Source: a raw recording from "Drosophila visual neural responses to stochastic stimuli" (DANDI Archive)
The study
The authors image motion-detection neurons in the optic lobe of living fruit flies viewing visual stimuli. Direction-selective T4 (light edges) and T5 (dark edges) cells compare signals from neighbouring points in space. The study alters ion channel expression in single cell types to ask how input timing relates to speed tuning.

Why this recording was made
It is one of many, across manipulated flies and genetic controls, and was not chosen for what it shows. This female has CT1, an amacrine cell that inhibits T4, synaptically blocked by tetanus toxin (T4T5_GC6f_CT1_TNT). T4 and T5 express GCaMP6f, brighter as calcium rises. Left panel: fluorescence, fixed contrast. Right panel: dF/F against each pixel's 25th percentile in the clip, -25% (black) to +371% (white), dim pixels damped. The clip covers 0 to 59.69 s, raw frames 1-780 of 12762, 4 averaged per frame (195 frames, about 0.31 s apart, taking 13 Hz as correct; the series header says 3 Hz). Stimuli and their times during the clip are not stored; scale and orientation are unknown. Stored frames appear motion-corrected: black margins and jumps can be artefacts, and horizontal stripes or uniform flicker are probably stray stimulus light.

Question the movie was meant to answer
Does T4/T5 fluorescence change during the clip in this CT1-blocked fly and, if so, where and when?

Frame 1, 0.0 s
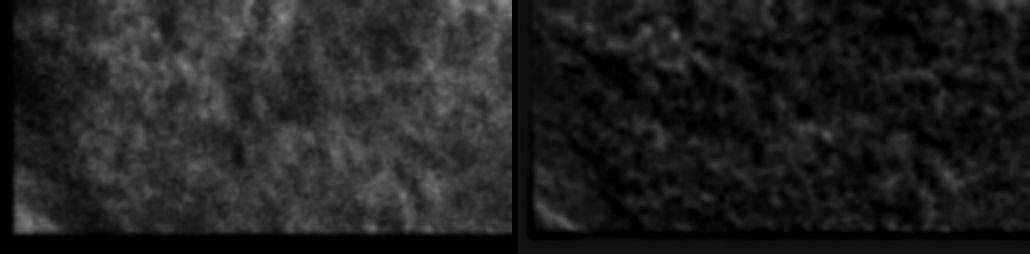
T4 and T5 cells are the fly's first direction-selective motion neurons. From other work, T4 dendrites in the medulla read light edges, T5 dendrites in the lobula read dark edges, and their axons sort into four lobula plate layers by preferred direction. Each cell compares inputs from neighbouring points in space: excitation from the centre is shaped by delayed or offset inputs, including GABA from CT1, a wide-field amacrine cell whose terminals act almost independently in each column. Here tetanus toxin cleaves CT1's synaptobrevin, so its vesicle release should be blocked, removing one brake while other inhibition remains. The recording can show how T4/T5 calcium behaves without that brake, though only comparison with controls could assign a change to CT1.

At the start, T4/T5 neurites appear to be near their low calcium level: GCaMP6f fills a mottled, densely packed neuropil, while dF/F is mostly dark with faint, scattered patches no stronger than the grain. A slightly raised patch beyond a dim, label-poor strip may be a separate layer or neuropil, or simply an edge effect. Because baseline is each pixel's 25th percentile, this means low for this clip, not silent. No organised response is visible yet.

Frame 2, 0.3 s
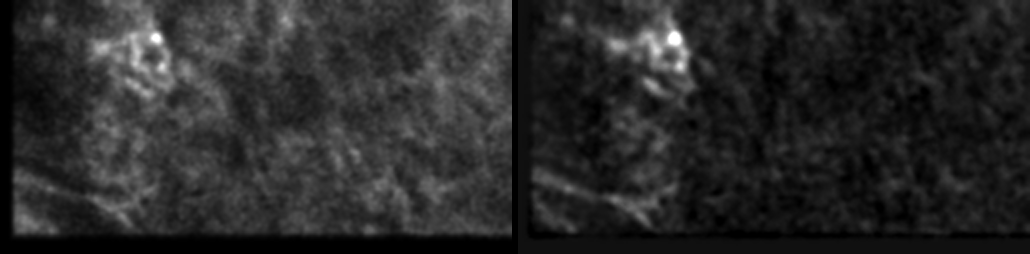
A small group of T4/T5 neurites has taken up calcium within about a third of a second, while most of the neuropil stays at its low level. Near one margin, a round, bouton-like swelling reaches the top of the dF/F range, and looping and elongated processes beside it brighten less strongly. At the same time, thin fibres light up along the dim strip and branch where they meet the mottled neuropil, and a much fainter neurite runs on from there toward the bright group. The strip therefore contains neurites, probably passing axons that were too dim to see at rest, and one of them may supply this group.

Excitation has probably depolarised these few cells and opened voltage-gated calcium channels, with the swelling strongest because calcium builds up quickly in small compartments. T4/T5 arbors are retinotopic, so a light or dark edge crossing a small part of the visual field would recruit such a local group, though spontaneous activity is possible. The unchanged surroundings argue against stray light or a whole-field focus shift. Nothing here yet isolates the loss of CT1 output.

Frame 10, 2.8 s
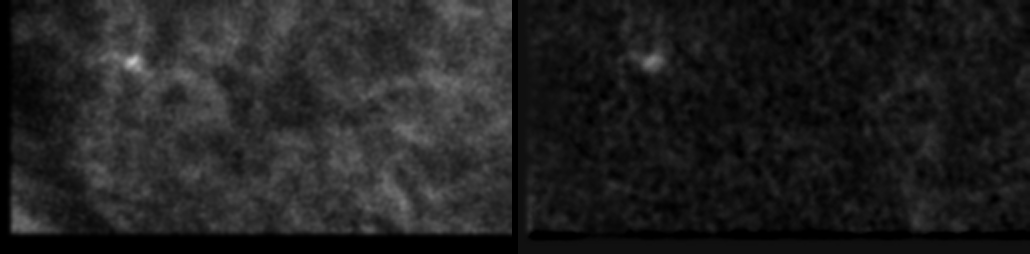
Activity passes between neighbouring T4/T5 compartments and then shuts off. By 0.6 s the first swelling has dimmed while a second beside it brightens to the top of the dF/F range. Both are visible at once, so this is a handover between structures rather than tissue drift. By 1.2 to 1.5 s two joined swellings and several thinner processes are loaded with calcium. They start to fade at 1.8 s, are nearly dark by 2.5 s, and leave one weak spot at 2.8 s. The fibres in the dim strip fall quiet earlier, by 1.2 s. They may belong to other cells, or an axon feeding this group may simply lose its smaller calcium load before the swellings do.

Strong calcium for over a second suggests continued or repeated excitation, since GCaMP6f usually decays within a few hundred milliseconds. Once the drive ended, pumps and exchangers probably cleared the calcium. An edge crossing adjacent retinotopic points would recruit neighbours in turn, but the stimulus is unknown. The activity stays local and ends promptly, so silencing CT1 has not caused runaway excitation here.

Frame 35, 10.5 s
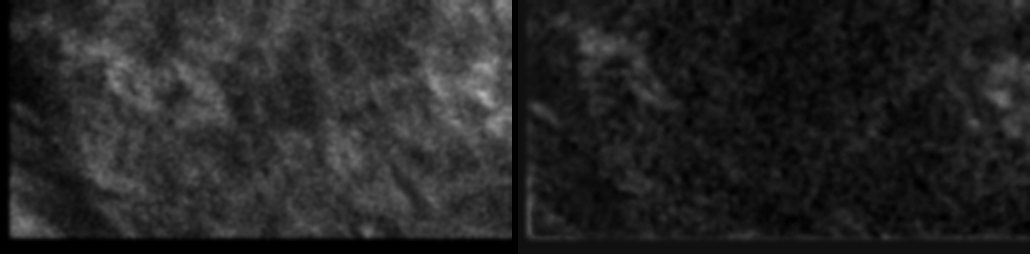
Separate small groups of T4/T5 neurites now take up calcium at different times. The weak spot left at 2.8 s fades by 4.0 s, returns by 5.2 s and is gone at 6.8 s, so the earlier shut-off was only a pause for that compartment. At 4.6 s a short beaded neurite beside it and a faint patch in the far half also light up. A thin process near the opposite edge of the neuropil is lit at 6.8 s. From 8.0 s the order becomes clearer: a beaded chain in mid-neuropil loads first, obliquely running neurites beyond it follow at 9.2 s, and several swellings at the far side peak at 9.8 s, after the chain has emptied. By 10.5 s that far patch is already waning, while a patch near the dim strip begins to load and a fibre in the strip lights up.

The succession from 8.0 to 9.8 s fits an edge crossing retinotopic neighbours away from the strip, whereas the scattered earlier events look more like separate local inputs. The near patch could mark the next edge or an unrelated input. Activity still stays confined without CT1 output, probably because remaining inhibition and spatially restricted excitation limit it.

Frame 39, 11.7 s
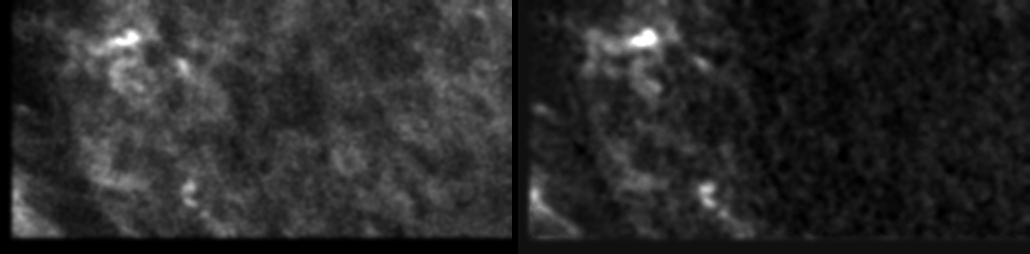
T4/T5 activity now concentrates on the side of the neuropil next to the dim strip, while the far half falls silent. The far patch fades by 10.8 s and is gone by 11.1 s, but the patch near the strip stays weakly active. This parting weakens the idea that one lasting input drove both.

Near the strip, a rod-shaped process with finer looping branches fills with calcium abruptly at 11.4 s, and by 11.7 s one end has swollen to the top of the dF/F range. It looks like part of one terminal arbor, in which depolarisation probably opens calcium channels throughout and calcium builds up most in a bouton. By 11.7 s a separate beaded chain and fibres beyond the strip also light up, so the label there is probably living neurites rather than an edge effect.

Near-simultaneous recruitment of separated groups suggests shared input, perhaps an edge crossing their part of the retinotopic map. Even with CT1 blocked, neighbouring neurites stay quiet.

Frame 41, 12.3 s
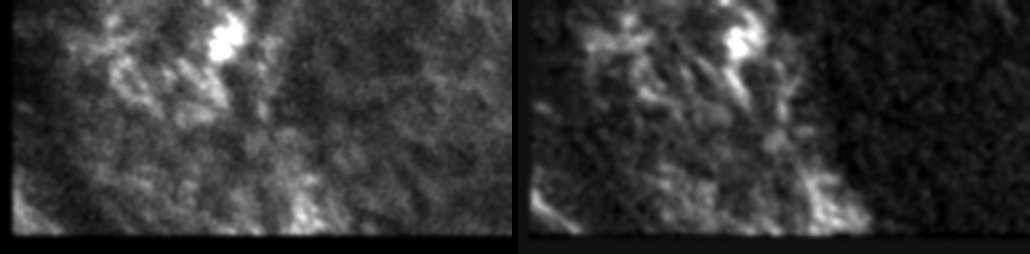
T4/T5 activity now advances across the neuropil as a broad front with an oblique leading edge, the widest recruitment so far: about half of the near side is active by 12.3 s. The rod-shaped process near the dim strip dims from 12.0 s, and the beaded chain shrinks to one bead, then loses its distinct signal. Deeper in, a two-lobed swelling reaches the top of the dF/F range at 12.0 s, and its attached neurite brightens by 12.3 s as calcium builds up there too. Many parallel neurites and a dense patch farther along have joined by then, strongest near the oblique boundary, beyond which the neuropil stays silent.

Retinotopic neighbours recruited in turn fit an edge or grating bar moving over the eye better than independent local inputs. Only a few of the earliest compartments have dimmed, and neurites beside the rod still brighten, so the active zone is widening as well as moving. Spread between cells is a less likely alternative. The silent far side argues against stray light. The response is no longer sparse, but still spatially bounded without CT1 output, probably because the excitation itself is local.

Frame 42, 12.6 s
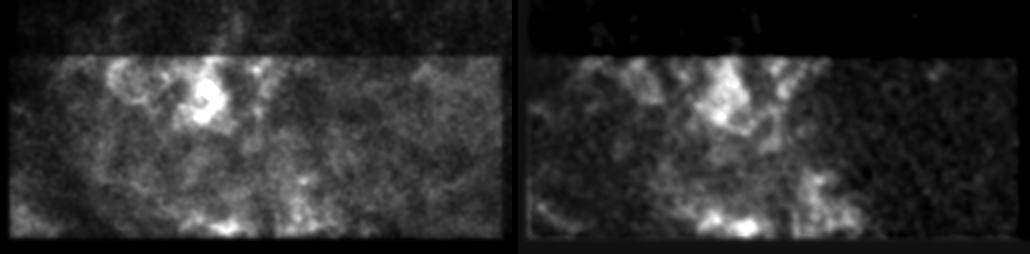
T4/T5 neurites in the half nearest the dim strip stay loaded with calcium while the neuropil beyond the oblique boundary remains silent, so the drive still reaches only part of the field. A dark margin, left where most of the averaged raw frames were shifted back, hides the site of the two-lobed swelling, leaving only a faint trace of it. The resting texture elsewhere still lines up with earlier frames, so the bright mass just inside the visible area is not that swelling displaced. It fills a neighbouring site that was only moderately active at 12.3 s. Calcium has probably built up in a second compartment, either farther along the same arbor, since the attached neurite ran this way, or in a neighbouring cell. Whether the first swelling has emptied cannot be judged here.

One compact group deeper in the neuropil also nears the top of the dF/F range, at about twice its level a third of a second earlier, so new neurites have been recruited there, as a moving edge would do. The boundary has hardly moved since 12.3 s and shows no sign of runaway spread without CT1 output.

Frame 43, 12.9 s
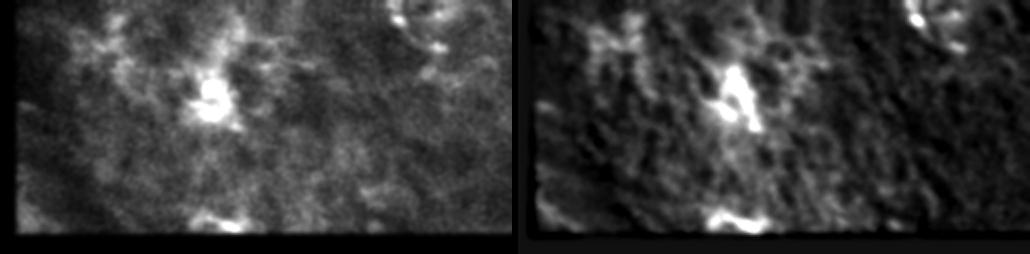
T4/T5 calcium is now concentrated in a few compact neurites, and the far half of the neuropil is no longer silent. A ring of beads, probably boutons of one or a few arbors, lights up there, well past the oblique boundary. The margin largely hid this site at 12.6 s, so its onset lies between 12.3 and 12.9 s. An edge reaching another part of the retinotopic map could recruit it, but its distance from the active side argues against simple cell-to-cell spread. Brain movement could also have brought it into focus.

The dense patch beside the boundary fades, while the bright mass resolves into a loop with two bouton-like ends. The older two-lobed swelling, in view again, has dropped to about half of its 12.3 s level, so activity has been handed on from that compartment to the loop. The compact deeper group stays active, supporting true recruitment there. Oblique dF/F grain comes with a small residual misalignment, so weaker changes, including faint activity just past the boundary, remain uncertain.

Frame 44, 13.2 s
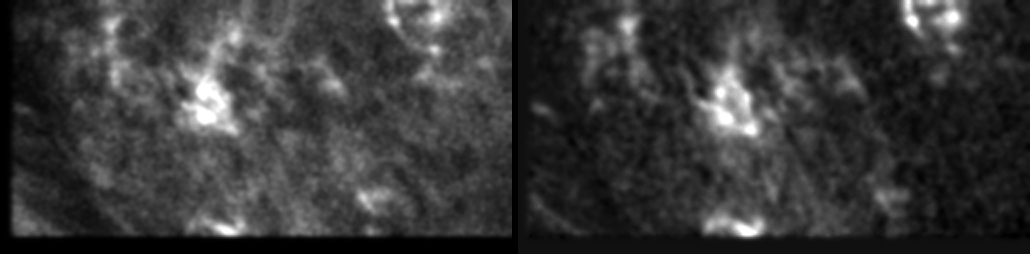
T4/T5 activity is shifting toward the far half of the neuropil: the central arbor starts to empty of calcium while the far one keeps loading. In the central loop, the links between swellings drop well below the top of the dF/F range within a third of a second, but several bouton-like beads stay near it. Drive to this arbor has probably weakened. Thin neurites have more membrane per volume, so pumps should clear them first, while boutons start from a higher load.

The far ring now has strong beads on both sides, which favours real recruitment over a brief shift into focus. Weaker groups now form an oblique line beyond the 12.3 s boundary, where the dense patch behind them has largely faded, so that boundary was a moving leading edge rather than a fixed border. The compact deep group persists. The oblique grain has eased, so these changes are more trustworthy than at 12.9 s, although slight tilt or depth movement could still contribute. An edge moving on fits this sequence, and most far neurites stay quiet even with CT1 blocked.

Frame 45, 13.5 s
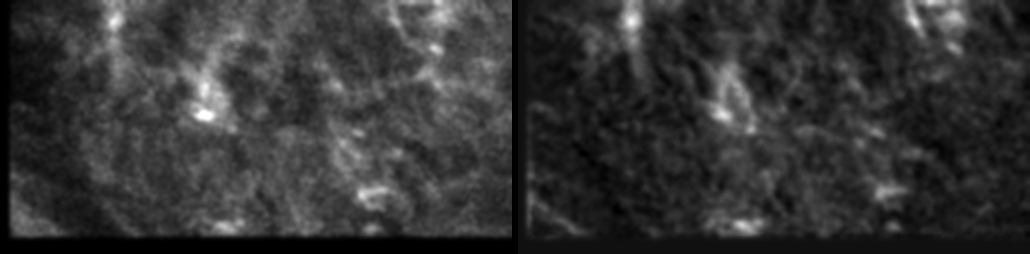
T4/T5 calcium is now falling in most of the groups that were active at 13.2 s. In the central loop, the beads drop steeply within a third of a second: one on the near flank loses its distinct signal, another falls to mid-range and only the largest stays bright. Having held calcium longer than the links, the boutons are now emptying too, as expected if drive has weakened and pumps and exchangers are catching up, at about the pace of GCaMP6f decay.

The far ring and the compact deep group also dim, so my reading that the far arbor was still loading did not hold beyond 13.2 s. Meanwhile the neurites along the leading edge, past the old boundary, still brighten, with small beads appearing beside a persistent far group. In the near half a process brightens into a streak, and a fibre by the dim strip becomes clearer. These gains argue against uniform defocus, though tilt could contribute. The far gains fit an edge still advancing, but the near-half streak lies well behind it and probably has its own local input. Calcium still clears promptly with CT1 blocked.

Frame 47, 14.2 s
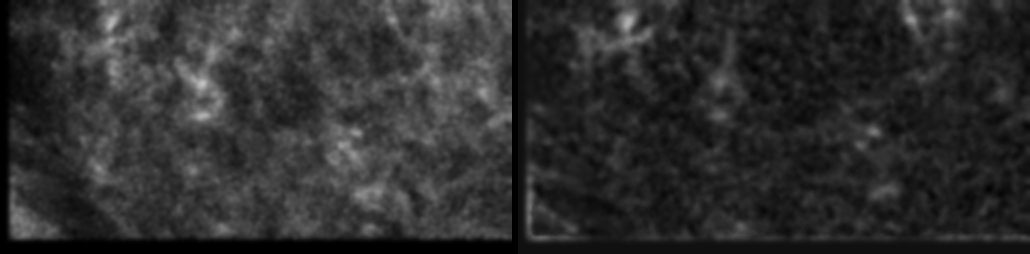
T4/T5 neurites across the neuropil empty of calcium almost together, ending most of the activity burst. The central loop falls steeply by 13.8 s, its links faster than its largest bouton, and retains only two faint swellings by 14.2 s. The deep group by the margin nearly disappears, the far ring drops to a few weak processes, and the leading edge of the front fades too. Most of the loss comes in the first third of a second, as expected if calcium influx stops and pumps and exchangers clear the load.

Such synchrony across separate arbors suggests a shared loss of drive, perhaps because the stimulus paused, changed or moved out of this part of the visual field. Some defocus may exaggerate it at 13.8 s, but resting neurites remain visible at 14.2 s while dF/F stays low.

One near-half group resists: its swelling stays loaded, and an adjoining oblique branch lights up at 14.2 s, so some local excitation probably persists. Blocking CT1 output has not prevented prompt, widespread recovery.

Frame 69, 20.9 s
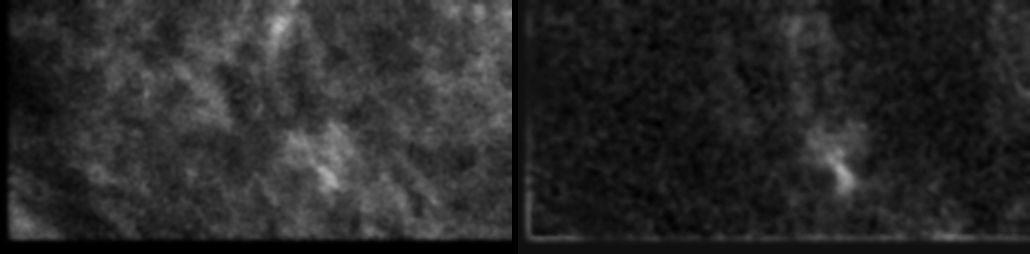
The T4/T5 population rebounds briefly, settles to its low calcium level, and then a different small group switches on. The shut-off at 14.2 s was only a pause: by 14.5 s about a quarter of the near half and a fifth of the far half are active again, weakly, and the deep group by the margin refills by 15.1 s. The near-half swelling stays strongly loaded through 15.4 and 16.3 s, although its oblique branch empties by 15.4 s. Both groups are weak at 17.5 s; the swelling flickers once more at 18.2 s, and by 18.8 s almost no distinct activity remains, probably because drive falls and calcium is pumped out.

At 19.7 s a bead and diffuse neurites light up around the central loop, and the deep group weakly returns. By 20.9 s these are dim, while an elongated process with a broader patch of branches, farther across the neuropil, fills with calcium and a fainter fibre runs toward the opposite margin. This may be one arbor or several neighbours sharing input. A moving edge could cause the handover, but separate local inputs fit too. The near-silence shows that blocking CT1 output does not hold these cells persistently active.

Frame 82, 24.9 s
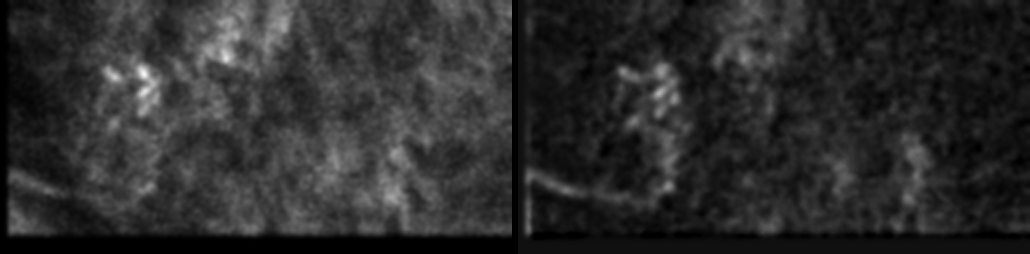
A T4/T5 cell appears to load with calcium along its axon and terminal arbor together, outlining a connected cell more completely than before. A single strong bead near the strip flares at 24.0 s and is already fading at 24.3 s. At 24.6 s a thin fibre across the strip is faintly lit, and by 24.9 s it is clear: it turns into a beaded neurite and leads to a cluster of bouton-like swellings. It follows, almost exactly, the route of the fibre that lit up at 0.3 s. This supports reading the strip as a passage for axons. Depolarisation probably spreads through the axon faster than these frames resolve, opening calcium channels in each bouton, though overlapping cells or a slight depth shift could add to the picture.

Before this, the elongated process fades by 21.5 s and is gone by 22.2 s. Neighbouring far-half neurites then flicker, an oblique branch at 22.8 s and paired beads at 23.7 s, before falling quiet at 24.3 s. At 24.9 s the patch by the margin and two far groups are also active, so shared drive to separate retinotopic points is likelier than a single narrow edge. Activity remains patchy with CT1 blocked.

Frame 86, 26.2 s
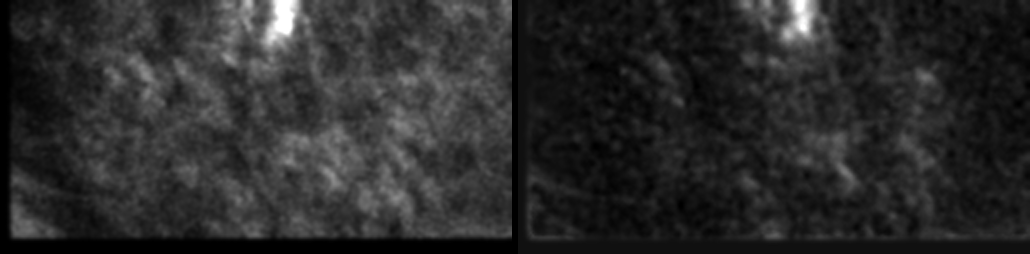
The T4/T5 population produces its second broad response, while the cell outlined at 24.9 s loads and empties as a unit. Its axon, beaded neurite and boutons all peak at 25.2 s, dim by 25.5 s and are nearly dark by 26.2 s. This joint rise and fall supports one connected cell more than chance overlap. A brief shift in depth is less likely, because neighbouring groups do not vanish with it. Depolarisation probably ended throughout the cell, and pumps and exchangers then cleared the calcium.

Beyond it, a band of neurites from the centre into the far half, including an oblique streak, fills from 25.2 s. By 25.5 s the band covers more than a quarter of the far half, as much as the burst at 13 s, and it weakens by 26.2 s. Its peak comes slightly after the near cell's, which fits an edge moving away from the strip, though the delay is only a frame or two. In the margin patch, one compact process climbs to the top of the dF/F range by 25.5 s and stays there at 26.2 s, although the branches around it fade. It probably still receives excitation. Unequal durations suggest that each group also follows its own local drive. Without CT1 output, recovery is still prompt in most groups.

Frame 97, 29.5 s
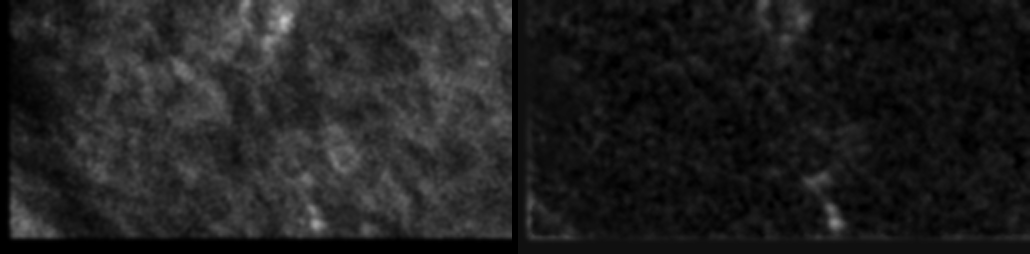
T4/T5 calcium first subsides, then a second set of neurites switches on in a band across the neuropil. Far-half groups are quiet by 26.8 s, and the compact process by the margin empties more slowly, dimming by 27.4 s, so its extra drive lasted only about a second longer.

Within a third of a second, at 27.7 s, a beaded process beside it jumps to the top of the dF/F range as beads light up near the opposite margin. A faint neurite runs between the two groups, clearer at 28.3 s. They may be parts of one long arbor, depolarised together, or separate cells sharing input. A diffuse oval patch, probably unresolved fine branches, peaks later, at 28.3 s, and is almost gone by 28.9 s, so it probably belongs to another cell.

By 29.5 s the margin group is weak, but the opposite beads remain loaded. Uneven decay along a single cell would require local differences in influx or clearance; separate cells remain plausible. Recovery without CT1 output is again prompt in most places.

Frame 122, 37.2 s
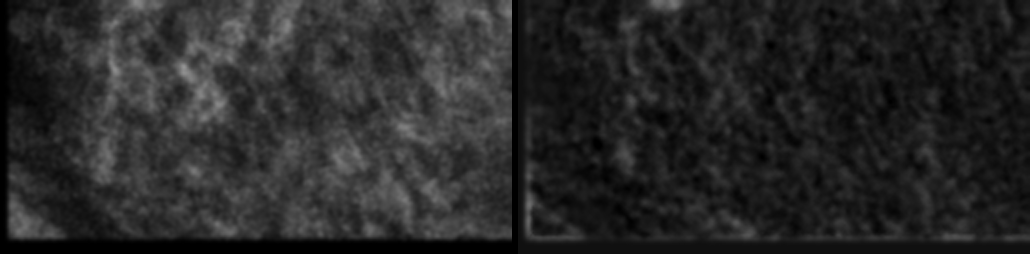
T4/T5 neurites return almost fully to their low calcium level, and the activity that follows is weaker than in the earlier bursts. The margin group and the opposite beads are both dark by 30.8 s, so the beads' longer response was only a brief delay in shutting off. At 32.0 s an oblique beaded process lights up beside the site those beads occupied. Nearby resting neurites have not moved, so this is probably a parallel neighbour with its own input, perhaps an adjacent retinotopic point. It is quiet by 33.2 s, when a small bead near the dim strip and faint neurites brighten modestly. The clearest response follows at 33.8 s, when a near-half cluster and separate beads in the far half load together. The far beads are dark by 34.8 s, but part of the near cluster returns at 35.4 s, so its input probably recurs. By 36.0 s almost nothing distinct remains.

At 37.2 s a long neurite beside the strip and a patch cut off by the margin gain calcium. The patch is the clearer gain; the neurite and fainter mottling could partly reflect a depth shift. Near-silence twice within seven seconds suggests that drive to these cells was weak or absent, and that losing CT1 output does not itself keep them active.

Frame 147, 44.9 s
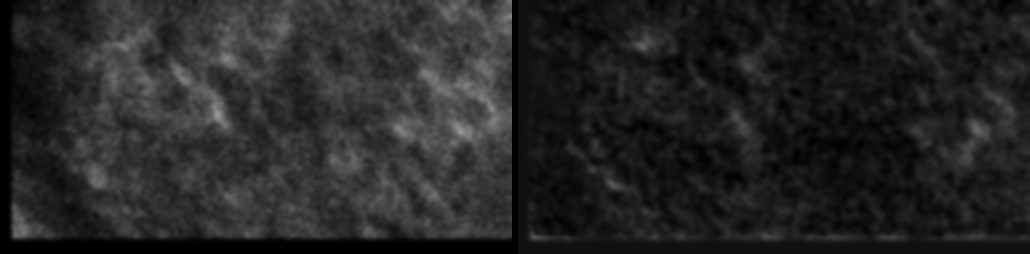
T4/T5 activity returns after another near-silent spell, now mainly along the neuropil's border with the dim strip. The margin patch and long neurite of 37.2 s are dark by 38.5 s, and only a modest near-half group lights up at 39.7 s. By 41.2 s beads within the strip and a branched cluster at its border load with calcium, as does a group near the opposite margin, so separated cells probably receive input together again.

By 42.5 s the far group and most of that cluster are quiet, but an elongated swelling, at about the site of one weaker bead, has been loaded since 41.8 s. It dips, then peaks at the top of the dF/F range at 43.1 s with beads in line behind it, and is already declining at 43.7 s. This suggests one arbor with repeated drive while its neighbours' drive ended. It is nearly empty by 44.9 s. Far-half swellings and a central oblique neurite load modestly at 44.3 to 44.6 s and are weakening by 44.9 s. Local drive thus persists unequally, but even this strongest response recovers without CT1 output.

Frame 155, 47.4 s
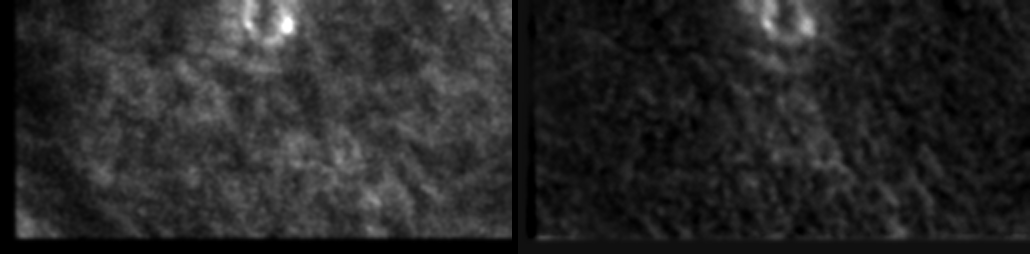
T4/T5 activity shifts from the far half of the neuropil toward its centre, the most ordered progression since 12.3 s. The neurites active at 44.9 s empty by 45.8 s, when a two-beaded process and a swelling at the far corner flare, then largely fade by 46.5 s. A broader far-half group loads at 46.2 s, and by 46.5 s a long curved neurite and two beads stand out. By 47.1 s these have dimmed, while branches nearer the centre and a ring of bouton-like swellings at the opposite margin are loaded. At 47.4 s the ring stays strong, and weak, diffuse activity extends obliquely from it toward the fading branches.

Successive recruitment with decay behind it fits an edge crossing retinotopic neighbours, here moving toward the strip, opposite to the earlier front. The early two-beaded process breaks this order, so separate local inputs remain possible. Resting neurites hold position, arguing against drift. Even with CT1 blocked, the activity stays a limited band and clears behind.

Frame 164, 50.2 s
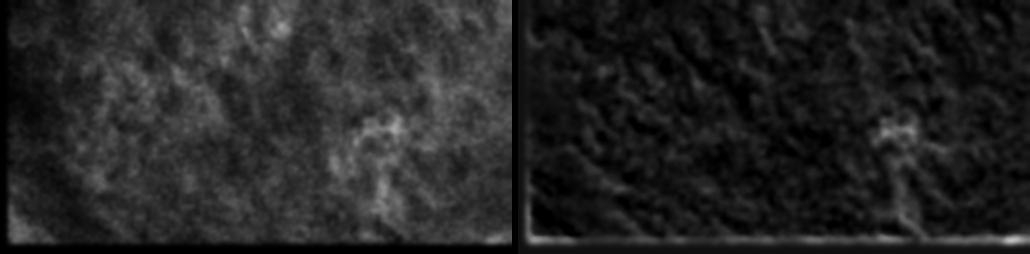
T4/T5 activity completes its progression toward the strip, then breaks up into brief, separate bursts. At 47.7 s a column of beads in the centre is loaded, and at 48.0 s a beaded near-half group follows as the column weakens, so the active band has crossed from the far half to the near half in about two seconds, as an edge crossing retinotopic neighbours would do. The near group is fading by 48.3 s, when a far-half group flares to the top of the dF/F range. This site lies outside the ordered sequence, so it probably has a separate input, perhaps a later edge. The flare is weaker by 48.6 s and gone by 49.2 s, suggesting a short drive followed by prompt clearance.

The ring of boutons at the opposite margin dims gradually over about two seconds and is barely raised by 50.2 s, probably because its excitation wanes rather than stops.

From 49.8 s two far-half swellings load. By 50.2 s they form a linked cluster with a stalk-like neurite, perhaps one arbor and its axon. Coarser dF/F grain and a bright border indicate misalignment, but raw fluorescence also shows this cluster, although a depth shift could contribute. Without CT1 output, responses remain local and transient.

